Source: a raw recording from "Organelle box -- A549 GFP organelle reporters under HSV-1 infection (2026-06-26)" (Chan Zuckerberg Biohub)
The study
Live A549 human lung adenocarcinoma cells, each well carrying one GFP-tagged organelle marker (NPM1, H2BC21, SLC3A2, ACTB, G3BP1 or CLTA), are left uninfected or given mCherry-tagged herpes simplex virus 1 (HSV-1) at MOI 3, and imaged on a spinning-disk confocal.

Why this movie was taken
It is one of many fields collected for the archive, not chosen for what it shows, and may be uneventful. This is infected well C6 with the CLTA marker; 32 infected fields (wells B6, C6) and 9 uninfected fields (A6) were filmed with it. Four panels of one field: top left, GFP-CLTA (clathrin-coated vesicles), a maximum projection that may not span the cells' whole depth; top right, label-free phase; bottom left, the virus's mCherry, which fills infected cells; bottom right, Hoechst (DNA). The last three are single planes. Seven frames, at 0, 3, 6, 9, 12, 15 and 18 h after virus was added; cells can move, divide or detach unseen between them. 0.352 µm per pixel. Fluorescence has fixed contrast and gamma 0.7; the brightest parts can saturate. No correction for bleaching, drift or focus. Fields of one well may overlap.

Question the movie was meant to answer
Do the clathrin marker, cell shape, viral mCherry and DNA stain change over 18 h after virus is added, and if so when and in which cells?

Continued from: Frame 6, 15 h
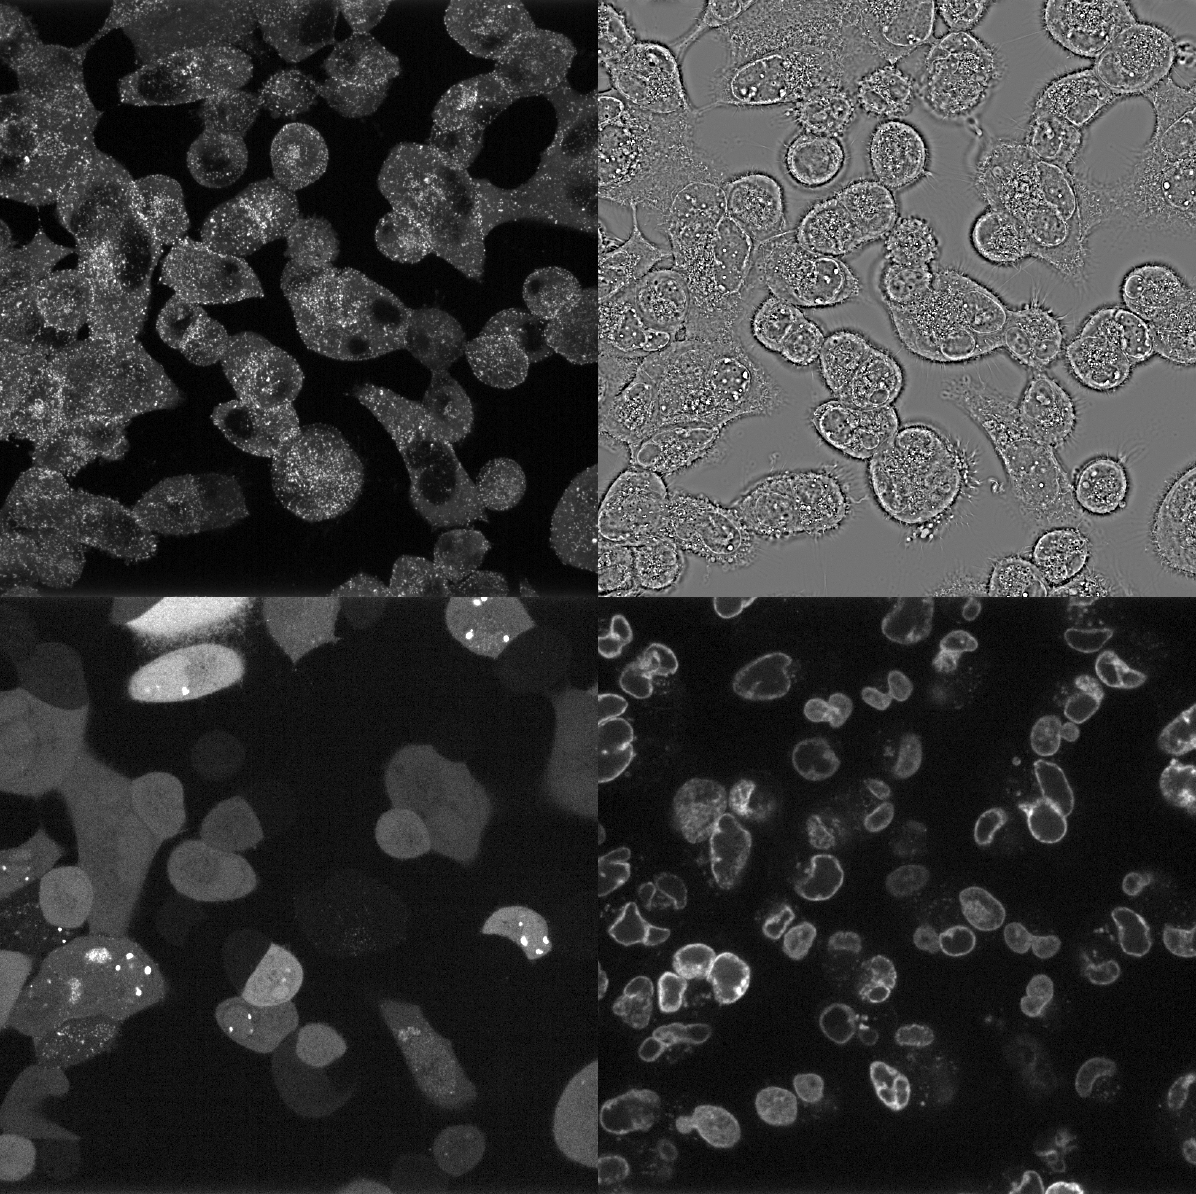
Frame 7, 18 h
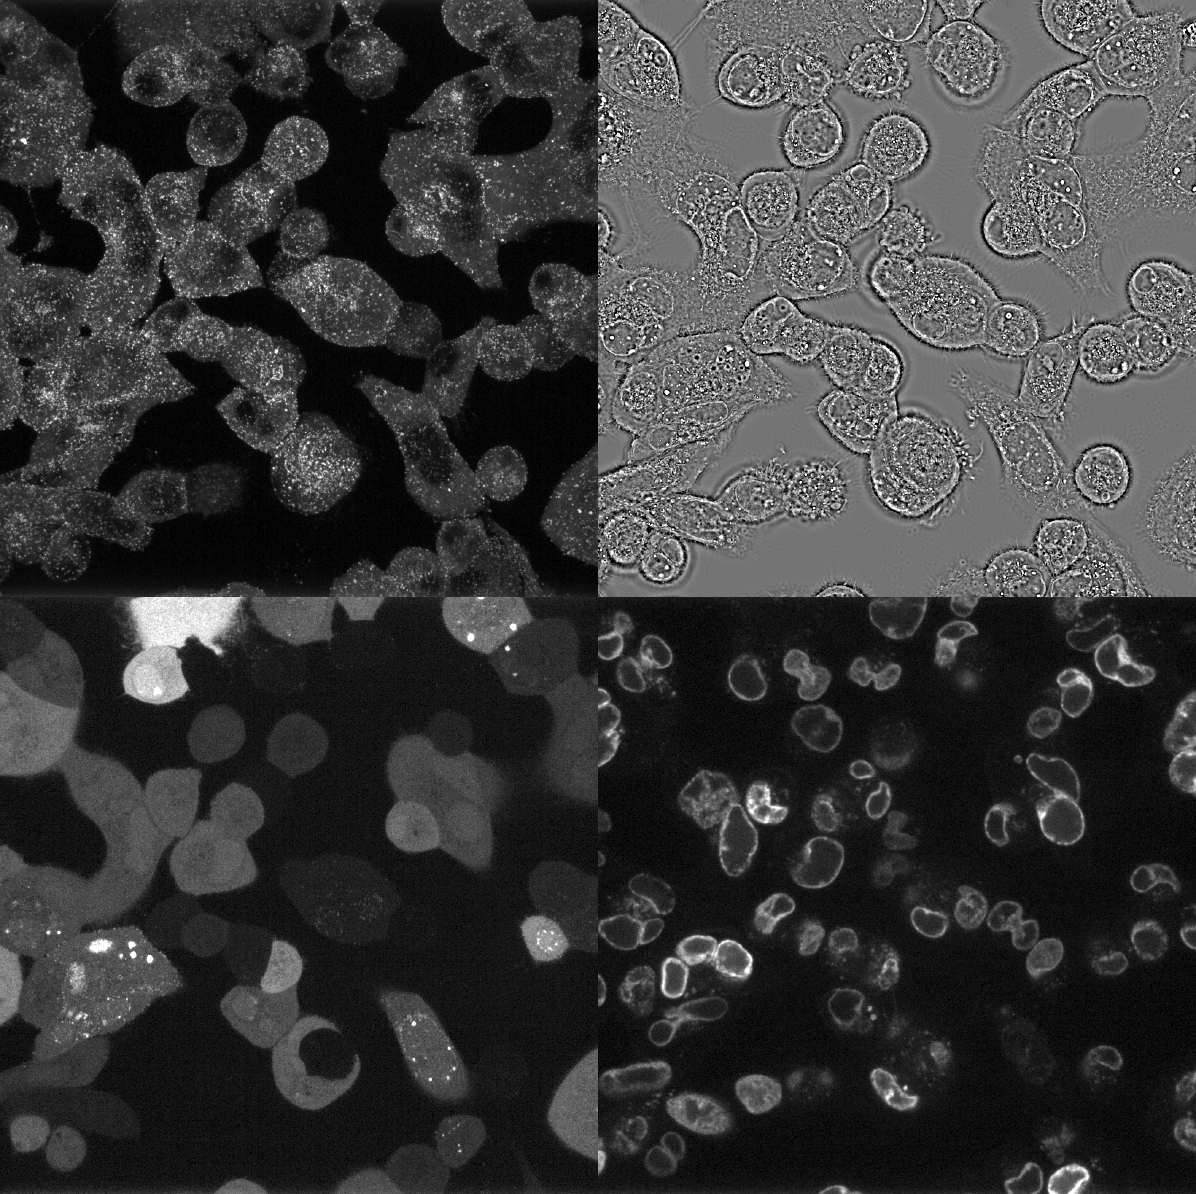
Infection is still spreading through the population at 18 h while the earliest infected cells change shape. The upper-edge cell is still gaining mCherry, with only a small part saturated, and its spindle-shaped neighbour has rounded. The isolated round cell above mid-sheet, negative at 15 h, now makes weak mCherry, so here rounding preceded detectable reporter.

The rounded group low in the middle has reversed its pattern. The larger cell, faint at 15 h, is about four times brighter and forms an mCherry crescent, its bright partitioned nucleus to one side. It curves around a round region almost without mCherry, which contains faint, uneven Hoechst signal, while phase shows nested outlines. The small bright cell is no longer separate in this plane: it may have moved out of the plane, broken down, or merged with the crescent cell. The dark region is probably the mCherry-poor neighbour, stacked or enclosed; a vacuole is less likely because it seems to contain DNA.

Marginated DNA persists in many positive cells, consistent with sustained replication compartments. In the elongated lower-right cell, which remains spread, mCherry spots are brighter and now scattered around the nucleus.

Clathrin puncta persist in most positive cells. By contrast, an mCherry-negative cell at lower left is blebbing, with dim GFP-CLTA and indistinct DNA. It is probably dying, but its adjoining cell keeps a filled nucleus, so infection need not be the cause.

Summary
HSV-1 reprogrammed these A549 cells at a different pace in each cell. At 0 h they formed a tight sheet, with GFP-CLTA in fine puncta and juxtanuclear clusters where the trans-Golgi network and recycling endosomes normally lie. Cells began to part at 3 h, before any made detectable viral mCherry; bare area grew from about 1% of the field to 5% at 6 h, 20% at 9 h and a third by 15 h. Reporter first appeared at 6 h, clearest in one spread cell at the upper edge, and by 9 h at least a dozen cells were positive. DNA moved toward the nuclear rim from 3–6 h, and hollow nuclei were plain by 9 h, as expanding replication compartments would cause (PMC6832731). From 12 to 18 h reporter strengthened, more cells became positive and many rounded, though some stayed flat. Differences in genome number, cell state or the start of transcription probably explain the stagger; second-round infection is also possible, since later waves of viral expression were seen in fibroblasts at 8 and 11 h (PMC6570482). Clathrin puncta persisted but were often scattered, suggesting reorganised endosomal or trans-Golgi membranes, which in other work help envelop new virions (PMC3066548).

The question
The movie, set beside three uninfected and two other infected fields, answers most of it. All four features change. Cell shape starts to change at 3 h, but most parting comes between 6 and 12 h. mCherry appears in a few cells at 6 h, about a dozen or more at 9 h and most by 18 h. DNA margination is seen in about a quarter of mCherry-negative nuclei measured at 6 h, in nearly all positive ones at 9 h, and is widespread by 15–18 h. Clathrin changes least clearly: compact clusters become fewer from about 6 h, but rounding alters what the projection samples, and puncta density hardly changes. The uninfected fields never show mCherry or comparable margination; their cells stay mostly flat, close their gaps, keep juxtanuclear clusters and divide through the 18 h. The other infected fields part, marginate and turn on mCherry like this one. Infection is therefore well supported as the cause of these three changes, and less firmly of clathrin redistribution. The controls were one sparser well, and three-hour gaps blur cell identity.

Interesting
1. Cells loosened and shifted chromatin to the rim before detectable reporter; one was round and negative at 15 h, then weakly positive at 18 h. Early viral proteins, entry signalling or stress could act before mCherry accumulates. The order is fairly certain and uninfected fields did not show it, but the mechanism is open. Compare UV-inactivated virus at matched density, and stain for ICP4 at 3 h.

2. Bright mCherry spots accumulated in only some positive cells, including flat ones from 9 h; in the elongated lower-right cell they were absent at 12 h, clustered beside the nucleus at 15 h and scattered around it at 18 h. They could be lysosomes storing acid-resistant mCherry, or viral assemblies. Their appearance is certain, their identity is not. Test with LAMP1 or LysoTracker and capsid staining, and check whether GFP-CLTA overlaps.

3. A small positive cell lay on a negative spread pair at 12 h; all drew into one rounded group at 15 h, and at 18 h a newly bright crescent surrounded a dark, round region while the small cell was no longer separate. One cell may have engulfed another (entosis), two may have fused, or they may be stacked and shifted in the single plane. More than one cell is clearly present; which process occurred is not. A membrane-dye z-stack with frequent imaging would decide, and infected and uninfected fields should be counted.

